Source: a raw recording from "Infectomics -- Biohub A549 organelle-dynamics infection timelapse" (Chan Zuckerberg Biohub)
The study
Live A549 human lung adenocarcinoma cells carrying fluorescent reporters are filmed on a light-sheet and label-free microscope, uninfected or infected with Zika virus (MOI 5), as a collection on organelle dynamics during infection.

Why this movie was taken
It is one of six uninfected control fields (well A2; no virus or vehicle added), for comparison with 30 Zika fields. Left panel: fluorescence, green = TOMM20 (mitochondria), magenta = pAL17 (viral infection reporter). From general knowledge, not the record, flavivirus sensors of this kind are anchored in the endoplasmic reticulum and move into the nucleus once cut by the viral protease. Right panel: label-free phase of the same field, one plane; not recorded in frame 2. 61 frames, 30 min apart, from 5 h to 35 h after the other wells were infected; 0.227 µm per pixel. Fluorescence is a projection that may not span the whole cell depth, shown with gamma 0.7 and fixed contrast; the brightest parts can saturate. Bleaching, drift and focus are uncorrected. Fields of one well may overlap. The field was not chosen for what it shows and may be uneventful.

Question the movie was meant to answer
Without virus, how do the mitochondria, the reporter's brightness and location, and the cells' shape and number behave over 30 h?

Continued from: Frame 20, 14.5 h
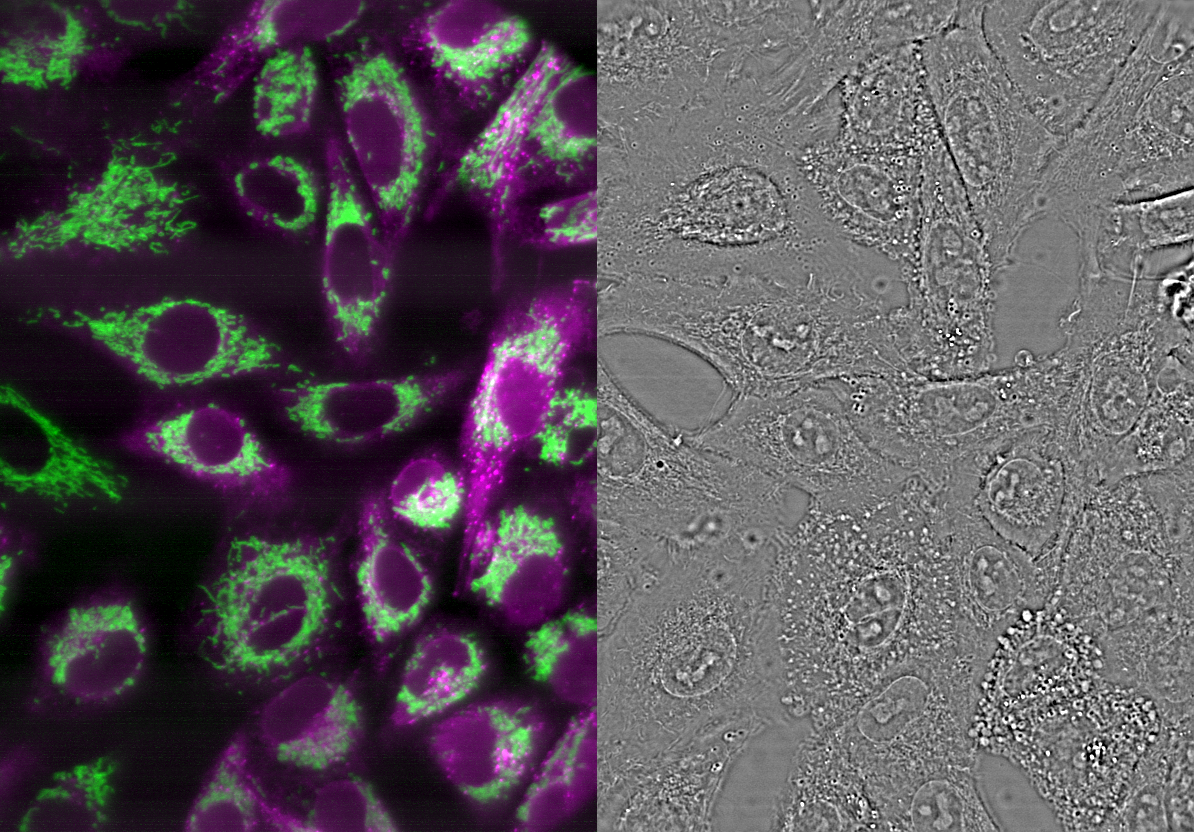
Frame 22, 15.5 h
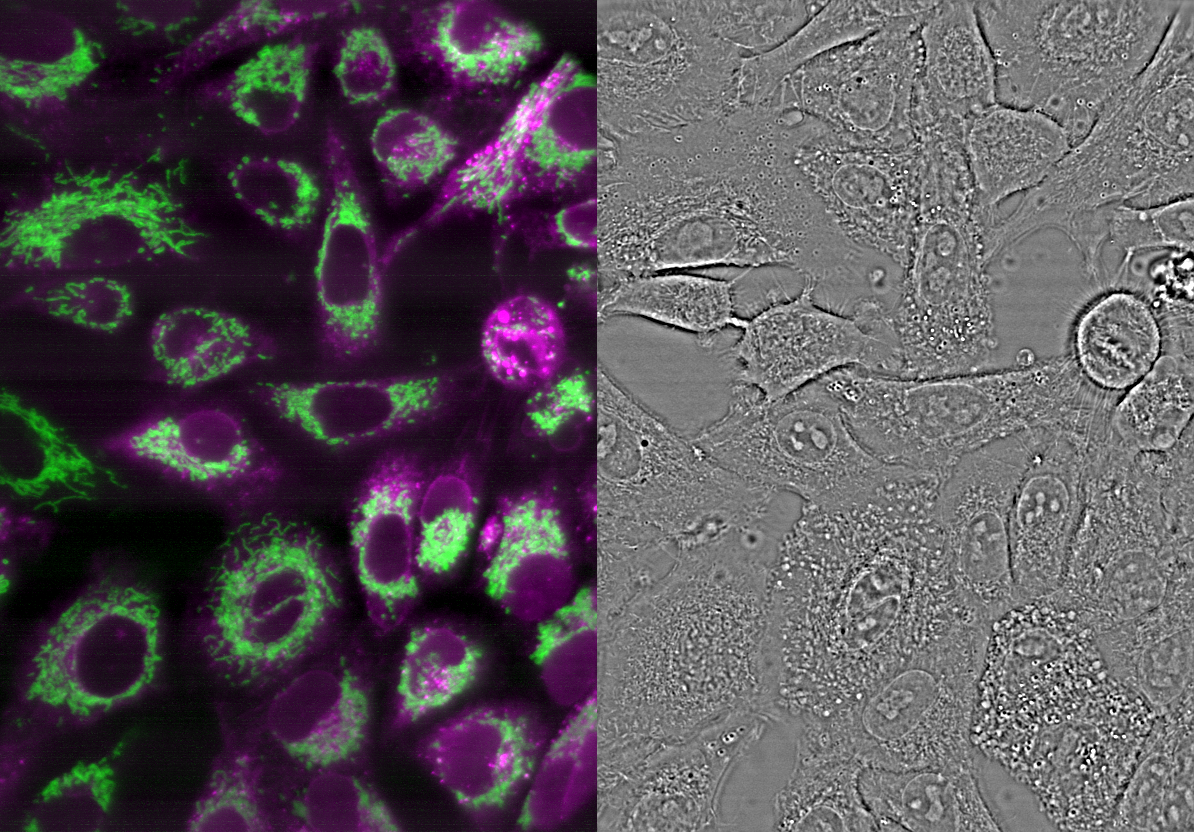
Two more cells divide and a third enters mitosis, so the control population keeps proliferating. The neighbour below the upper-left cell and a flat cell near the top both contract by 15.0 h into angular shapes with their nuclear outlines lost and mitochondria across the former nuclear area. By 15.5 h each has become two daughters carrying mitochondria. Neither is seen fully round, although a brief round stage could fall between samples. pAL17 crosses parts of the new nuclear areas, probably compact overlying ER again.

The elongated pAL17-bright cell is still flat at 15.0 h but round by 15.5 h, with a bar-like structure in phase that is probably its aligned chromosomes. pAL17 forms bright clumps around a clear centre: its ER is probably excluded from the spindle region, the reverse of a nuclear reporter signal.

The compact second-division daughter flattens beside its neighbour with its nucleus intact, confirming it was not in mitosis. The lower-left cell's mitochondria spread into a ring around its nucleus.

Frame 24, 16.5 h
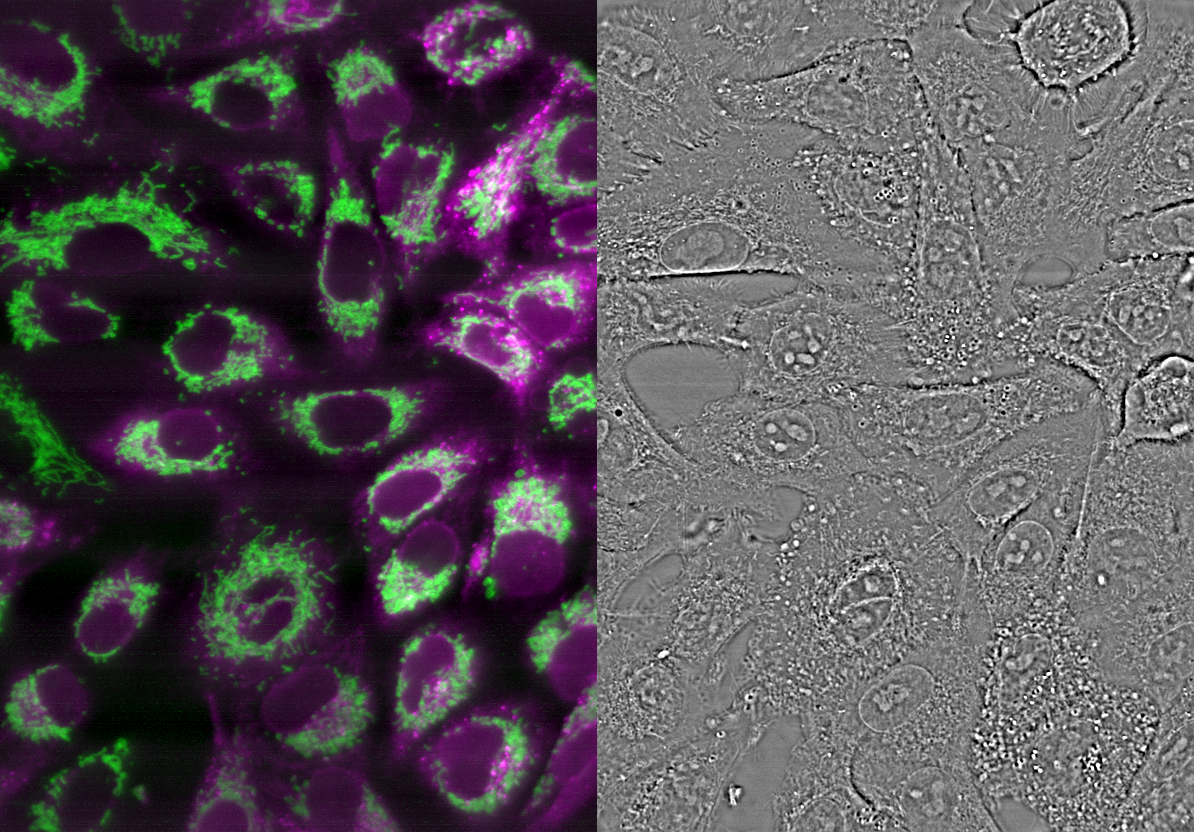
The control cells keep proliferating: the mitosis caught at 15.5 h finishes, another cell divides, and one more rounds up. The round pAL17-bright cell has become two daughters by 16.0 h, one still tapered with pAL17 across its centre. By 16.5 h both are spreading side by side, with re-formed nuclei circled by mitochondria and bright pAL17 confined mainly to the cytoplasm. The clear-centred and overlying patterns thus both resolve without virus.

The lower-left cell, broad at 15.5 h, is sharply contracted at 16.0 h and two separated daughters with nuclei by 16.5 h. As in the previous two divisions, no fully round stage is sampled, so cleavage and early respreading can fit within about half an hour.

Near the top edge, a cell spread at 16.0 h is round with retraction fibres by 16.5 h, its TOMM20 and pAL17 clumped around a darker centre, probably mitosis.

Both pairs of daughters born by 15.5 h flatten, and their mitochondria redistribute into caps or rings around clear nuclei.

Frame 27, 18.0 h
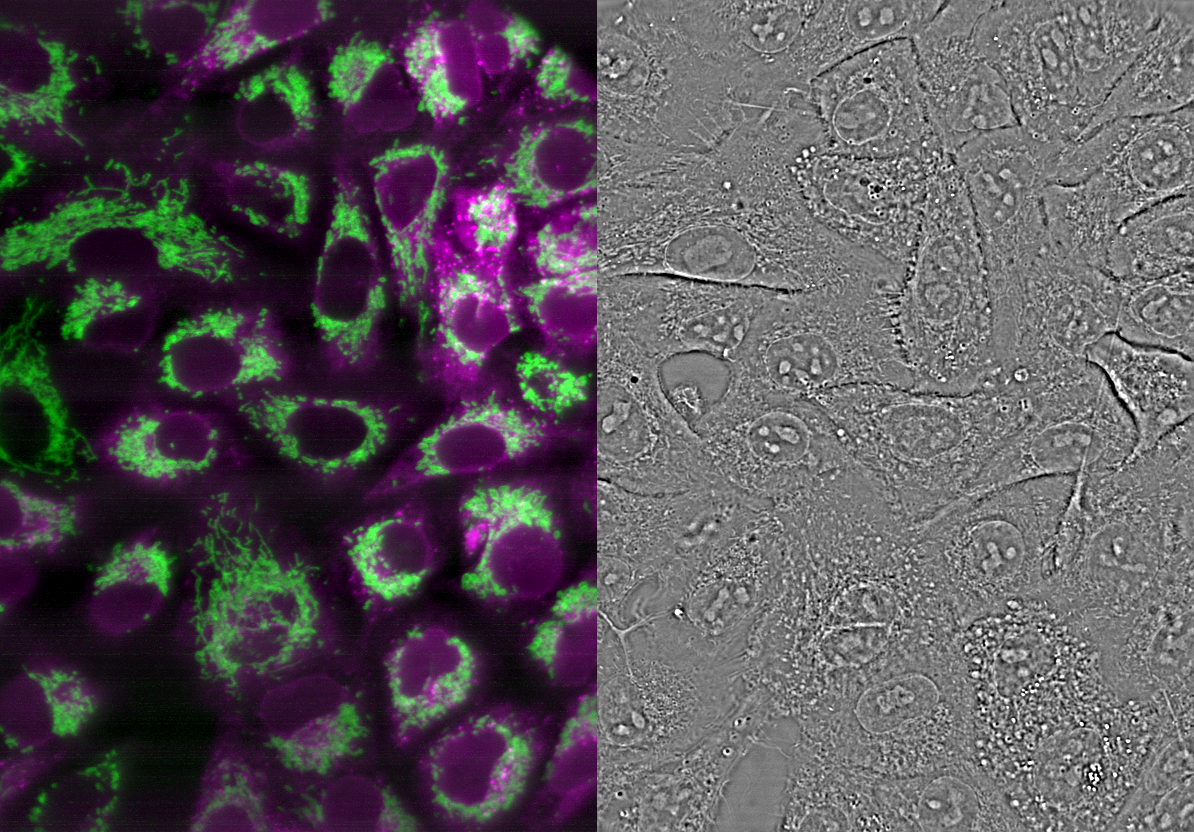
The sheet closes its remaining ground more than it multiplies. No new cell divides, but the rounded cell near the top finishes mitosis: by 17.0 h it is already flat, and by 18.0 h two neighbouring cells, probably its daughters, have nuclei and dense mitochondria. Several gaps between cells shrink or vanish as margins spread into them, although the lower gap persists.

The nearly pAL17-negative cell crawls in from the left edge, its long mitochondria now enclosing a visible nucleus. Two formerly touching cells right of the paired nuclei separate, the upper one trailing a thin pAL17-bearing process. Around the paired nuclei, mitochondria extend as long threads toward the cells above, probably along microtubules.

One bright daughter shows a pAL17 line across its rounded nucleus, possibly ER in a nuclear fold. The angular cell at the right edge stays contracted for 1.5 h without dividing, so contraction alone does not mark mitosis.

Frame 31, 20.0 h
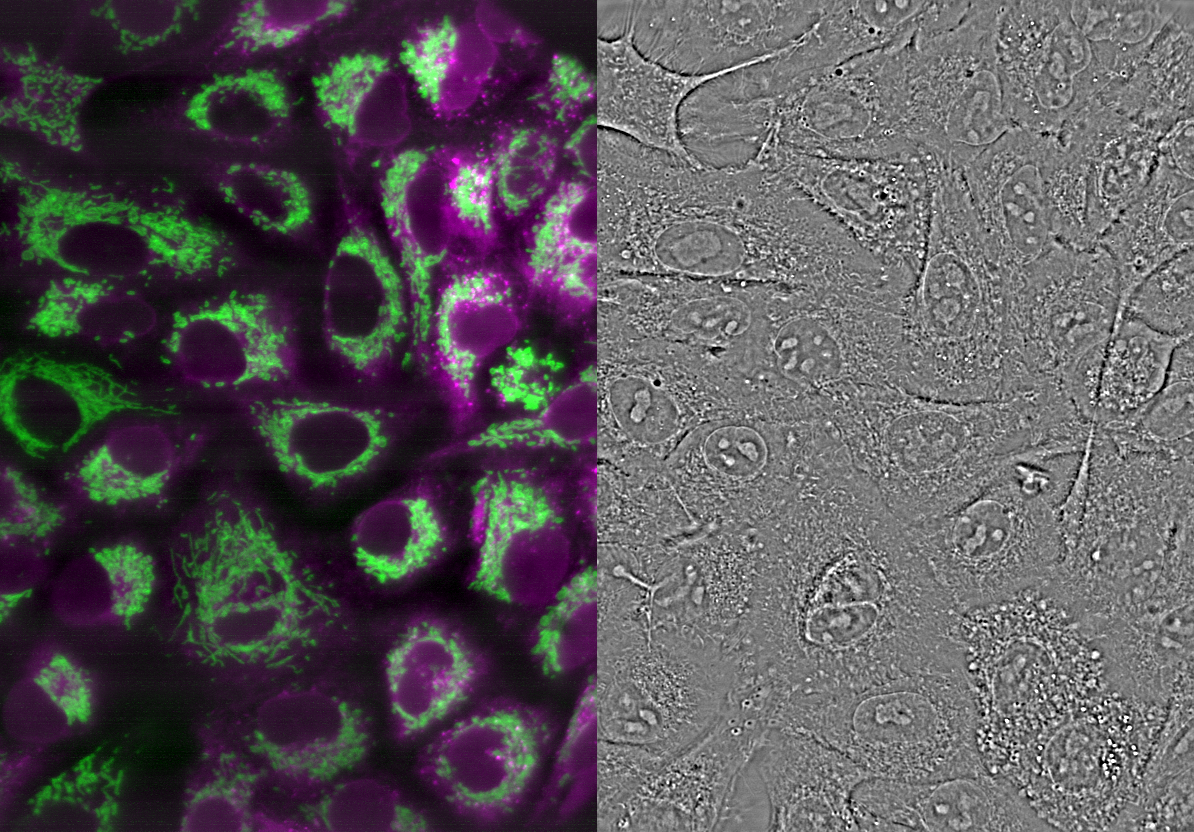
The sheet continues to divide while closing its gaps. Near the right edge, a flat cell rounds up by 19.0 h and flattens again by 19.5 h, leaving two neighbouring cells that are probably its daughters. By 20.0 h the upper-left corner cell has contracted, leaving stretched processes and newly bare ground. Its clear nuclear area is lost and TOMM20 spreads across it. Together these suggest mitotic entry, though no cleavage is visible yet.

The angular cell relaxes to a broad, granular shape by 19.5 h, then compacts again. Its TOMM20, already clumped at 18.0 h, becomes coarser and brighter by 19.5 h, probably fragmented or swollen mitochondria under stress; its fate is open.

Its neighbour below crawls toward the right edge, trailing mitochondria and a pAL17-bearing rear. The smooth gap left of centre closes by 18.5 h.

The pAL17 line in the bright daughter's nucleus shortens to a notch and disappears, supporting a transient nuclear fold. pAL17 stays mainly cytoplasmic.

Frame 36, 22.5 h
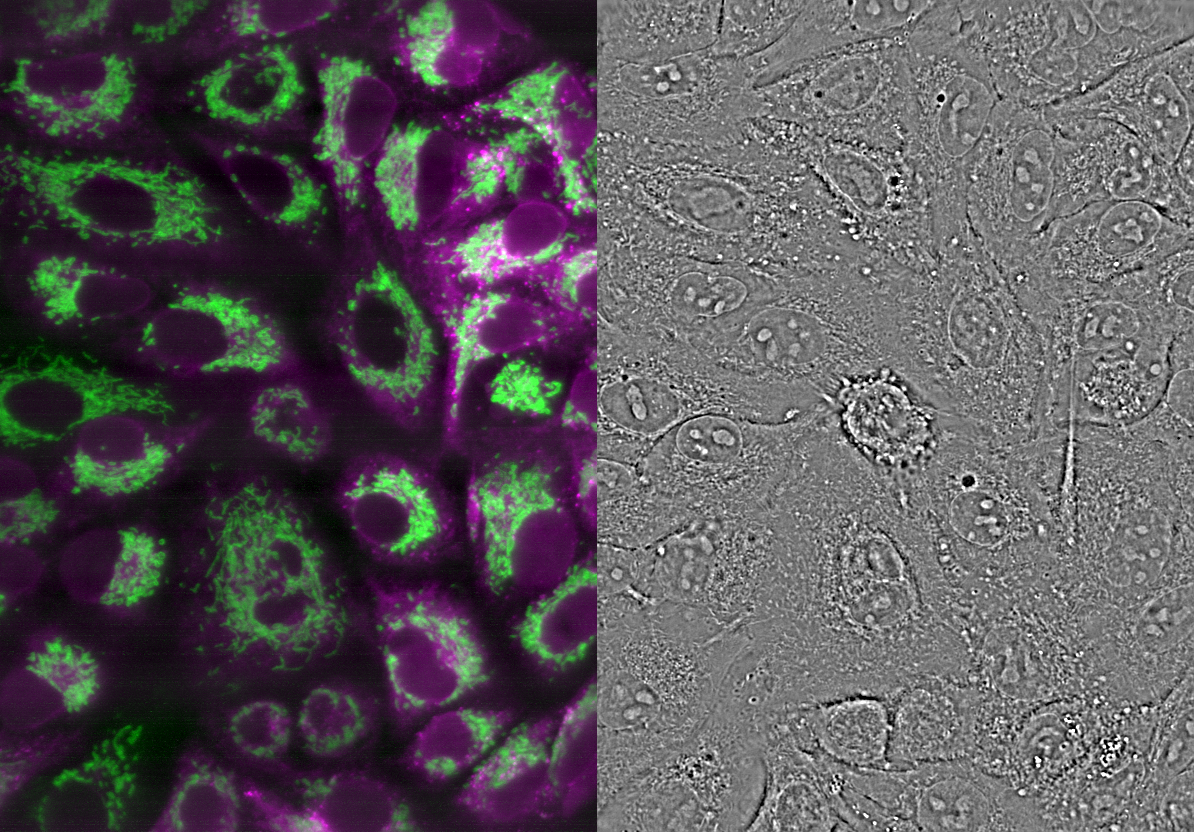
The control cells keep proliferating: two more divide, and a third has probably entered mitosis. The lower of two granular cells is round by 20.5 h, its TOMM20 and pAL17 in clumps, and two daughters by 21.0 h; its granules evidently do not block division. The cell near the bottom edge rounds by 22.0 h and is two touching daughters by 22.5 h.

Right of centre in the sheet, a flat cell contracts to a triangle by 22.0 h as pAL17 begins to cross its nuclear area. By 22.5 h it is round with a blebbed margin and short mitochondria around a darker centre. This fits mitosis, but blebbing also occurs in dying cells, so its outcome will decide.

The upper-left corner cell respreads around a clear nucleus by 21.0 h and covers its bare ground. Only one cell is visible, so the suspected mitosis remains unconfirmed; a sister could lie outside the field.

The cell with clumped TOMM20 persists without lysing or recovering its network. The paired nuclei still share one mitochondrial surround.

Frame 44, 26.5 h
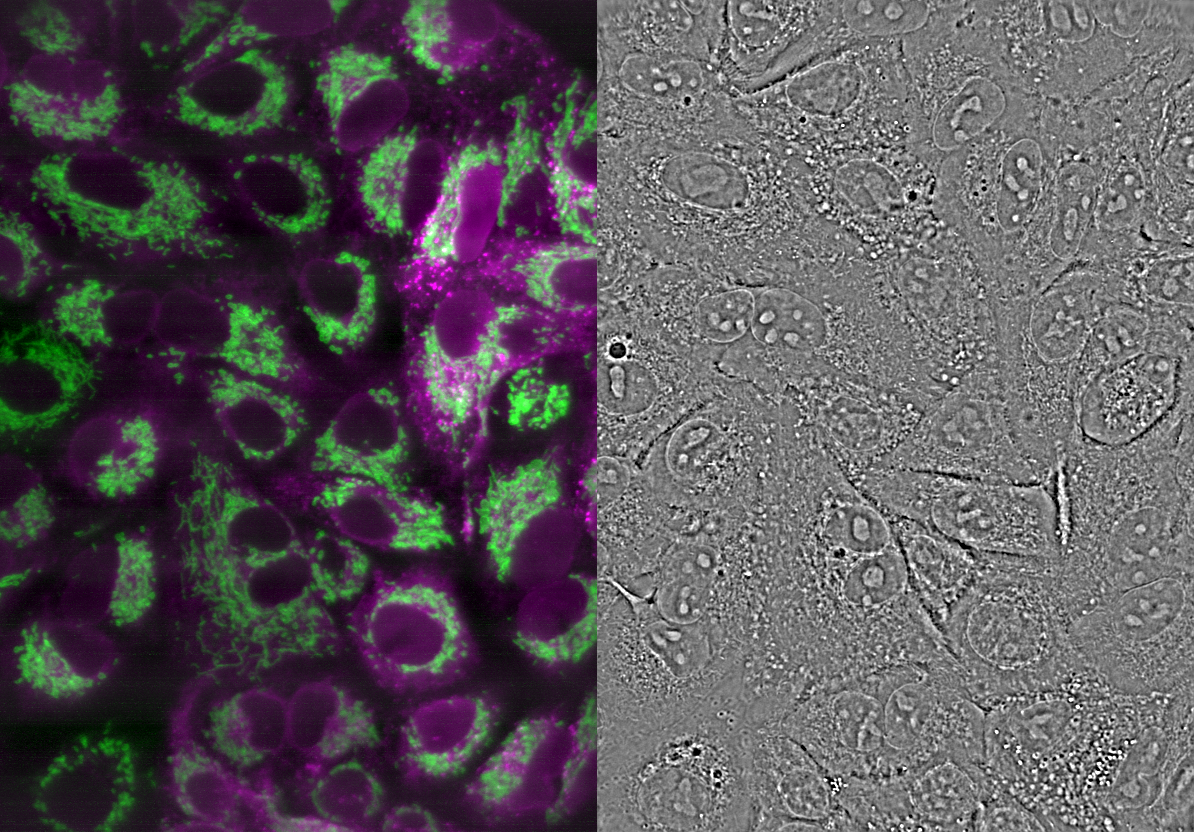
The control cells keep multiplying: two more divide, and a third near the bottom edge rounds up at 23.0 h, though its daughters are hard to trace. The blebbing cell is two TOMM20-bearing daughters by 23.0 h, so its blebs belonged to mitosis, not death. The spread cell above and beside it is intact at 23.0 h, round at 23.5 h and two daughters by 24.0 h. Cells cut by the frame also round at the top edge (25.0 h) and contract and bleb at the bottom edge (25.5 to 26.0 h), probably in mitosis.

All four daughters persist to 26.5 h with re-formed nuclei. The blebbing cell's upper daughter flattens quickly, while its sister wedges beside the paired nuclei as a sharp-edged triangle. The touching daughters near the bottom edge now have adjacent nuclei with mitochondria on their outer sides.

One pAL17-bright cell at the right has a nucleus brighter than its neighbours', and it brightens by about a quarter as it narrows between 25.0 and 25.5 h. The nucleus stays intact, so this is not mitosis; squeezing may have thickened it in projection, or uncut reporter may have entered. Either way, strong nuclear pAL17 can occur without virus.

The clumped-TOMM20 cell spreads, then compacts again, its network unrecovered.

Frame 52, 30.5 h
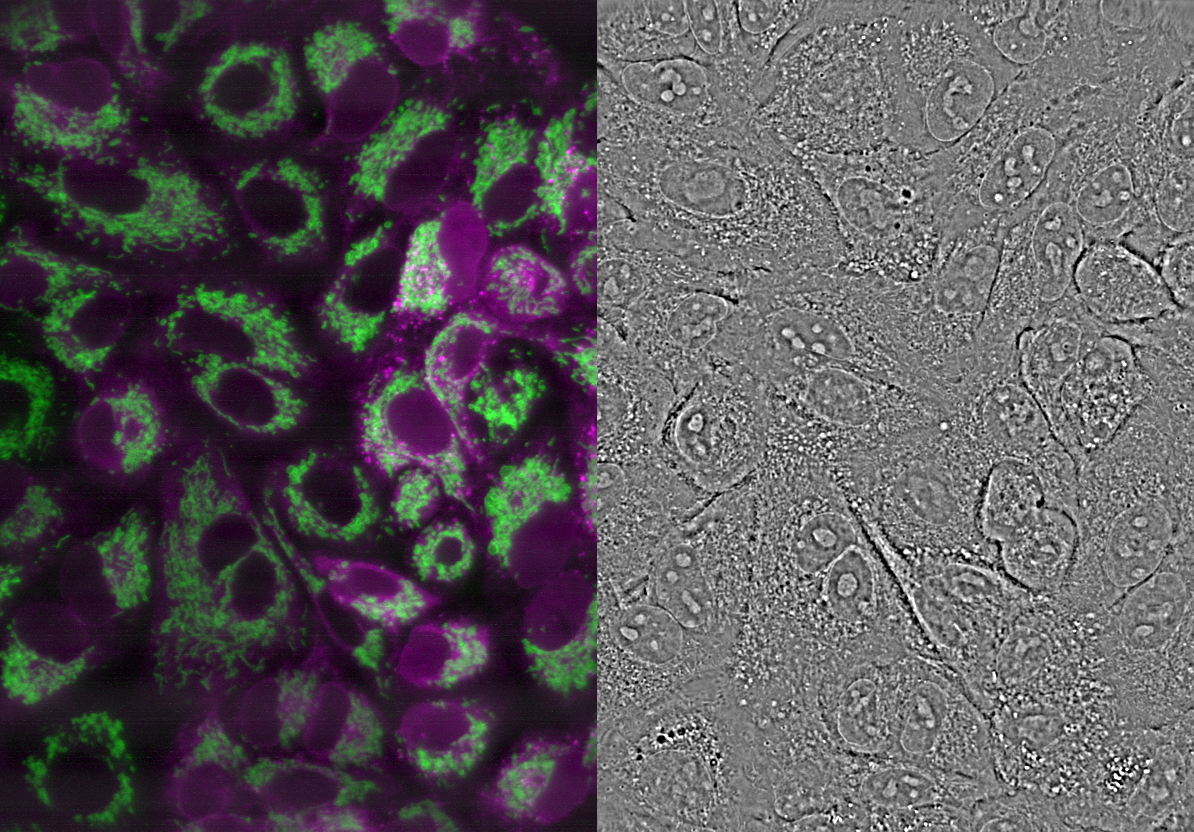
The control sheet keeps dividing even as cells pack more tightly. The cell with a mitochondrial ring to the lower right of the paired nuclei is flat at 26.5 h but round by 27.0 h, with a central bar that is probably its metaphase plate. By 27.5 h it is two daughters, which are spreading with re-formed nuclei at 28.0 h. Above it, another cell moves right, mitochondria cross its nuclear area, and it contracts to an angular shape at 29.0 h before forming two blebbing daughters by 29.5 h, smooth and still touching at 30.0 h. A pAL17-bearing cell near the right edge contracts by 30.0 h. At 30.5 h it is compact with TOMM20 and pAL17 across its centre, either in mitosis or newly divided from a partly visible neighbour.

The unusually pAL17-bright nucleus dims by about a fifth as it broadens and rounds. The brightest cytoplasm across the sheet fades almost as much, so the dimming only weakly favours squeezing over reporter entry. Its nucleus stays intact.

Above the paired nuclei, two touching cells part, and the right one's mitochondria spread from a cap around its nucleus. The clumped-TOMM20 cell survives, now cupped by a neighbour, its network still fragmented.

